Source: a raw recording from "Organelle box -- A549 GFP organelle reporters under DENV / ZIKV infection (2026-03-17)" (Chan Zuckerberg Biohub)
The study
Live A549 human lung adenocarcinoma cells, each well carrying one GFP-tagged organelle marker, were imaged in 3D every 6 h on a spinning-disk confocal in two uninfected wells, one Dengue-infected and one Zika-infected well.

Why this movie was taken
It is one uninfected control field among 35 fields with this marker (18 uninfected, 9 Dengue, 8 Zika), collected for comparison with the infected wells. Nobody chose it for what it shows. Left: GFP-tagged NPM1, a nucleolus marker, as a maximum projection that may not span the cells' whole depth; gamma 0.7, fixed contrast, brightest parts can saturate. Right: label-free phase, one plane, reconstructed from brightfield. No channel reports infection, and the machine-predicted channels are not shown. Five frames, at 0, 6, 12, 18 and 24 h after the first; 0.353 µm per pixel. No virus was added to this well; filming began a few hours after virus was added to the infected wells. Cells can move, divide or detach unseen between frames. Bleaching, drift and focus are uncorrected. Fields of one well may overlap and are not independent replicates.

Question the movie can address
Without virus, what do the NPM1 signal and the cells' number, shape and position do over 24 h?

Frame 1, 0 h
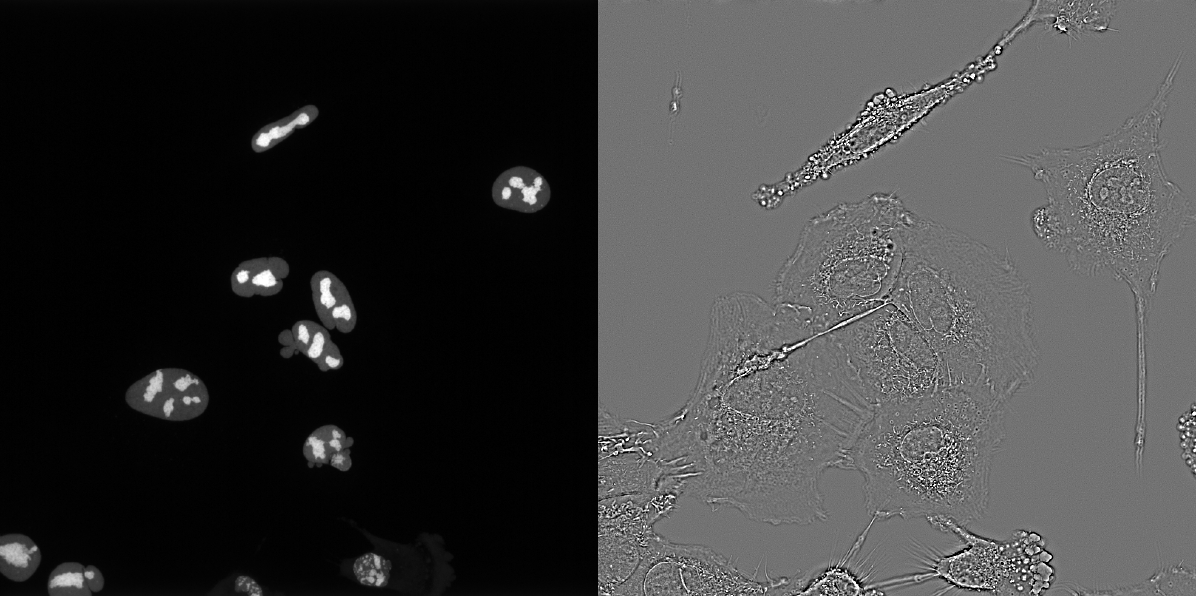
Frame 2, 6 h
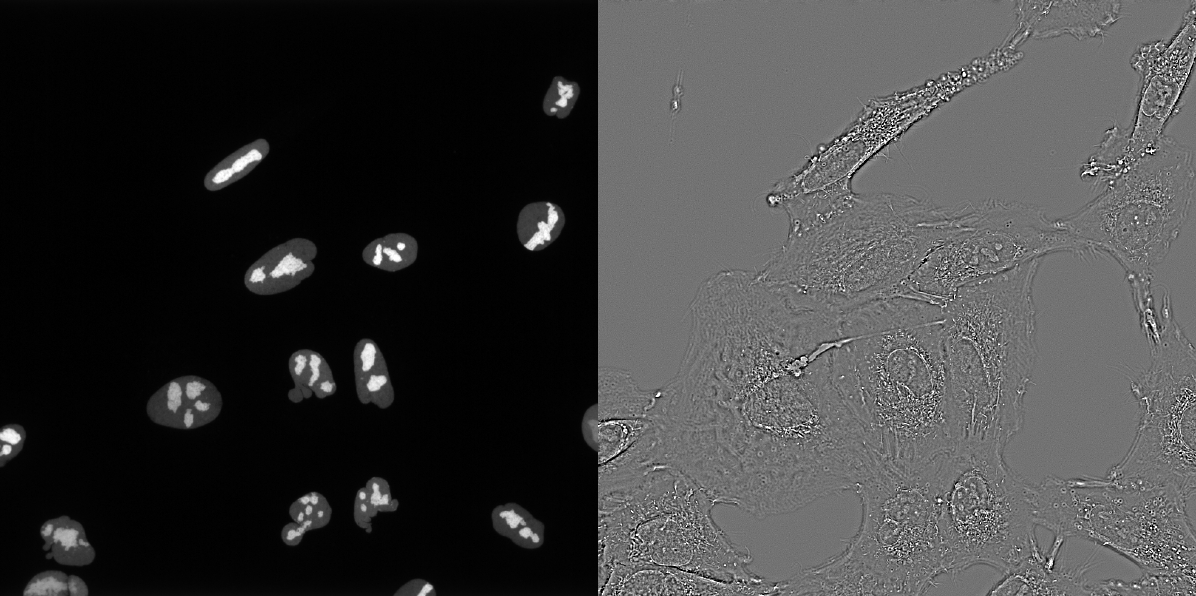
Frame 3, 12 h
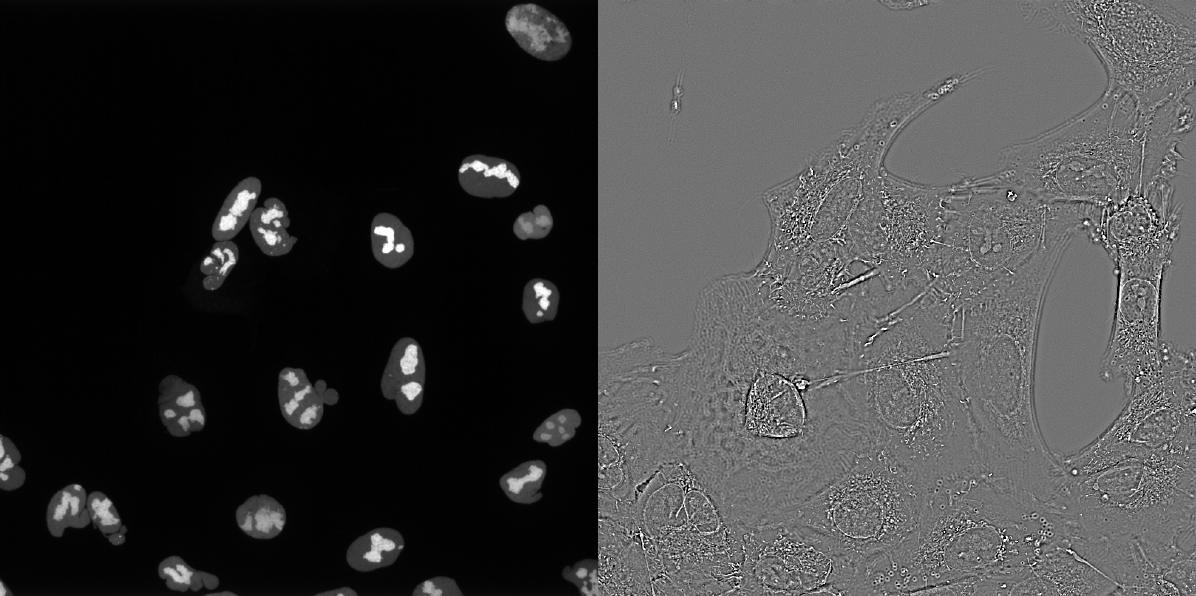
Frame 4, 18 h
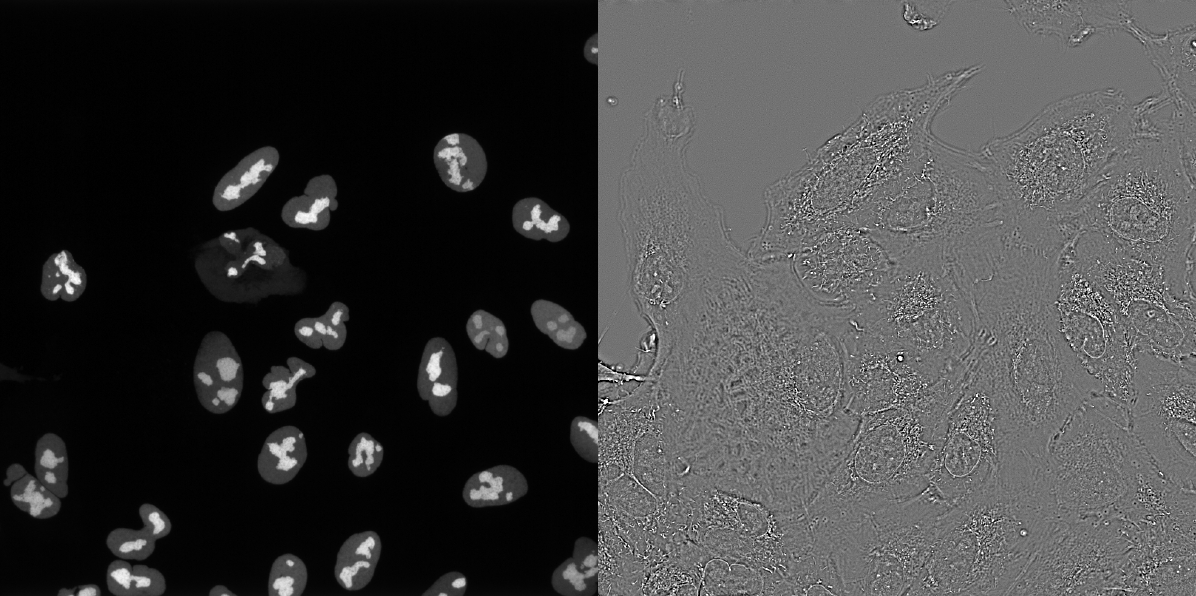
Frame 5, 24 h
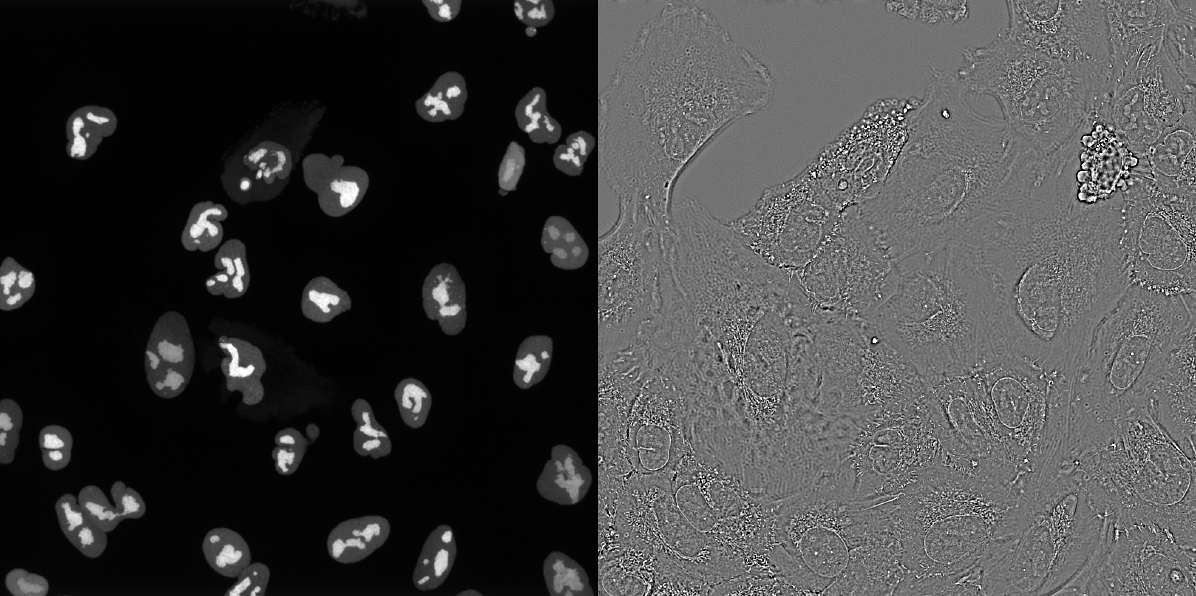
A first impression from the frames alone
NPM1 fills the cytoplasm while nucleoli stay bright, without a matching sister. Seen: at 18 h one cell has NPM1 throughout its cytoplasm, a dim nucleoplasm and bright, thin nucleoli. At 12 h its probable predecessor had a much fainter halo. The likely sister at 18 h has no clear halo. Known: NPM1 exchanges between the condensed nucleolus and a dilute nucleoplasmic pool, and cytoplasmic NPM1 left from mitosis should be re-imported over time. Inference: the envelope ruptured, draining the dilute pool while the condensate held its content. This would make the two-phase distribution a natural readout of rupture in an uninfected cell. Identity across the 6 h gap is only probable, and a second mitosis or altered NPM1 export could also explain it.

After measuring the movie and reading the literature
One nucleus leaks NPM1 but keeps bright nucleoli
In one uninfected lung cancer cell, NPM1 protein dissolved in the nucleus appears to have spilled into the cytoplasm while its dense nucleoli stayed bright; a broken nuclear wall is the likeliest cause but was not tested, and most other leaky cells here do not show the same pattern.

What is missing comes first. Rupture needs an NLS reporter, a lamin or BAF/cGAS marker and dense time-lapse; none exists here. Mass balance was tried and went against pure redistribution: the cell's apparent total rises from 380 to 518, although a maximum projection cannot settle this.

NPM1 lives in dense nucleoli and a dilute nucleoplasm, and mixes with cytoplasm at mitosis before re-import (established knowledge). Cytoplasmic NPM1 after division is therefore ordinary. It appears in all 5 other movies opened, often in pairs with speckled nucleoli. In 4 of 4 such pairs with both nuclei measured, sister halos agreed within 1.6-fold, and by eye the halo had gone by the next frame in 6 of 7 events, untracked.

The 18 h cell differs. A nucleus at 6 h is replaced at 12 h by two lobed nuclei, probably its daughters. The lower has a faint halo and the upper only a trace. By 18 h the probable lower daughter's cytoplasm has risen from 7.8 to 37.6 and its nucleoplasm has fallen from 132 to 97, while nucleolar area (350 to 371 px), median (651 to 646) and sum (216 to 226) hardly change. The probable sister's nucleoplasm stays at 141, with no clear halo. This is 1 of 1 tracked pair.

The likeliest cause is an interphase breach of a misshapen nucleus (inference, about 55%). The nearest opened paper, PMC13761373, shows blebs forming within 12 h of mitosis and then rupturing in mouse fibroblasts; PMC8928808 shows weakened lamina at curved poles in A549 cells. Worsening failure to seal or import after division is the main rival (about 20%).

Several measurements oppose a general reading. Of 9 nuclei with surrounding signal and bright nucleoli, only 2, perhaps the same cell, had nucleoplasm below 120. No other movie met all three criteria. Other misshapen leaky cells had weak nucleoli of about 300. The focus cell's nucleoli were already smaller than its sister's at 12 h, and its nucleoplasm remains 2.6 times its cytoplasm. One 24 h leaky cell has undiminished nucleoplasm (157).

Projection could dim thin lobes and so account for part of the nucleoplasmic drop; it could not create cytoplasmic signal that follows one cell's outline. Frames 6 h apart leave identity inferred.

At 24 h one leaky cell holds a round NPM1-bright body of about 3 µm outside its nucleus, a micronucleus or displaced nucleolus, untested.

What remains new is narrow: one cell in which the dilute NPM1 pool leaves while nucleolar signal holds. The dataset record does not mention it, and keyword checks of three rupture papers found no nucleolar match.

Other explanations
1. Incomplete sealing or defective import carried over from the 6-12 h division and worsening; about 20%. For: halo present at 12 h, a trace in the sister too; lobed nuclei. Against: the rise from 12 to 18 h.

2. Altered NPM1 export, retention or expression; about 10%. For: the whole-cell total rises. Against: the sister is normal; nothing specific supports it.

3. Wrong identity or lineage across the gap; about 5% as an explanation of the whole time course. The 18 h pattern would remain, the 12-18 h comparison would not.

4. A second mitosis between 12 and 18 h; about 5%. Against: one cytoplasm, large full-strength nucleoli, 6 h too short. For: division produces halos in this dataset.

5. Early death or damage; about 5%. Against: the cell is spread with ordinary phase texture at 18 h. Its fate is unknown.

6. Imaging artefact for the cytoplasmic signal; below 1%, since it follows the cell outline and neighbours lack it. Projection could explain part of the nucleoplasmic drop (thin lobes look dimmer).

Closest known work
Nearest opened: PMC13761373 (passages). NLS-GFP time-lapse in mouse fibroblasts; nuclear blebs typically form within 12 h after mitosis and lead to ruptures. Same: recently divided, deformed nucleus that leaks. Differs: MEFs, an NLS reporter that shows rupture directly, no nucleolar protein in the passages read. What is left as new: one cell in which NPM1's dilute pool leaves while its nucleolar pool looks unchanged.

Others:
- PMC8928808 (passages): lamin-B dilution at curved poles of A549 nuclei in ordinary culture, tied to rupture; no nucleolar or NPM1 passage returned.
- PMC7529418 (keyword search only; abstract): spontaneous ruptures occur in cultured cells; no nucleol*, NPM1 or nuclear-body match.
- PMC12715200 (keyword search only; abstract): rupture is a hallmark of cancer cells; no match for nucleol*, NPM1, A549.
- PMC13366362 (keyword search only; abstract): induced rupture and repair; no match for nucleol*, NPM1, condensate.
- PMC8657813, PMC11888350, PMC12669966: not opened, abstracts only.
- The A549/U2OS paper on rupture and DNA-repair factors could not be opened: a lead from memory only.

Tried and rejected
- Mass conservation as proof: came out against (focus cell 380 to 518, sister 528 to 572), and a maximum projection cannot test it.
- The pattern as a general rupture readout: came out against (2 of 9; 0 of 5 other movies).
- Low nucleoplasm as specific: weak. The main movie's 5th percentile is 101, so some nuclei without halo are nearly as dim.
- Nucleolar stability: if the 24 h top cell is the same cell, its nucleolar median fell 646 to 559 while area rose 371 to 489 px and nucleoplasm rose 97 to 117.
- Following the cell to 24 h: totals are similar (518, 538) and both have a separate round body, but it would have moved about 42 µm into the spindle cell's place. Unresolved.
- Automated halo detection: one threshold merges nuclei with bright cytoplasm and picks up neighbours' cytoplasm, so its counts are approximate. Focus cells were re-measured in hand-set boxes.
- A 12 h rectangle overlapping a nucleus (130) was discarded.
- Infection link: not testable with one DENV and one ZIKV field opened; the case is in an uninfected well.

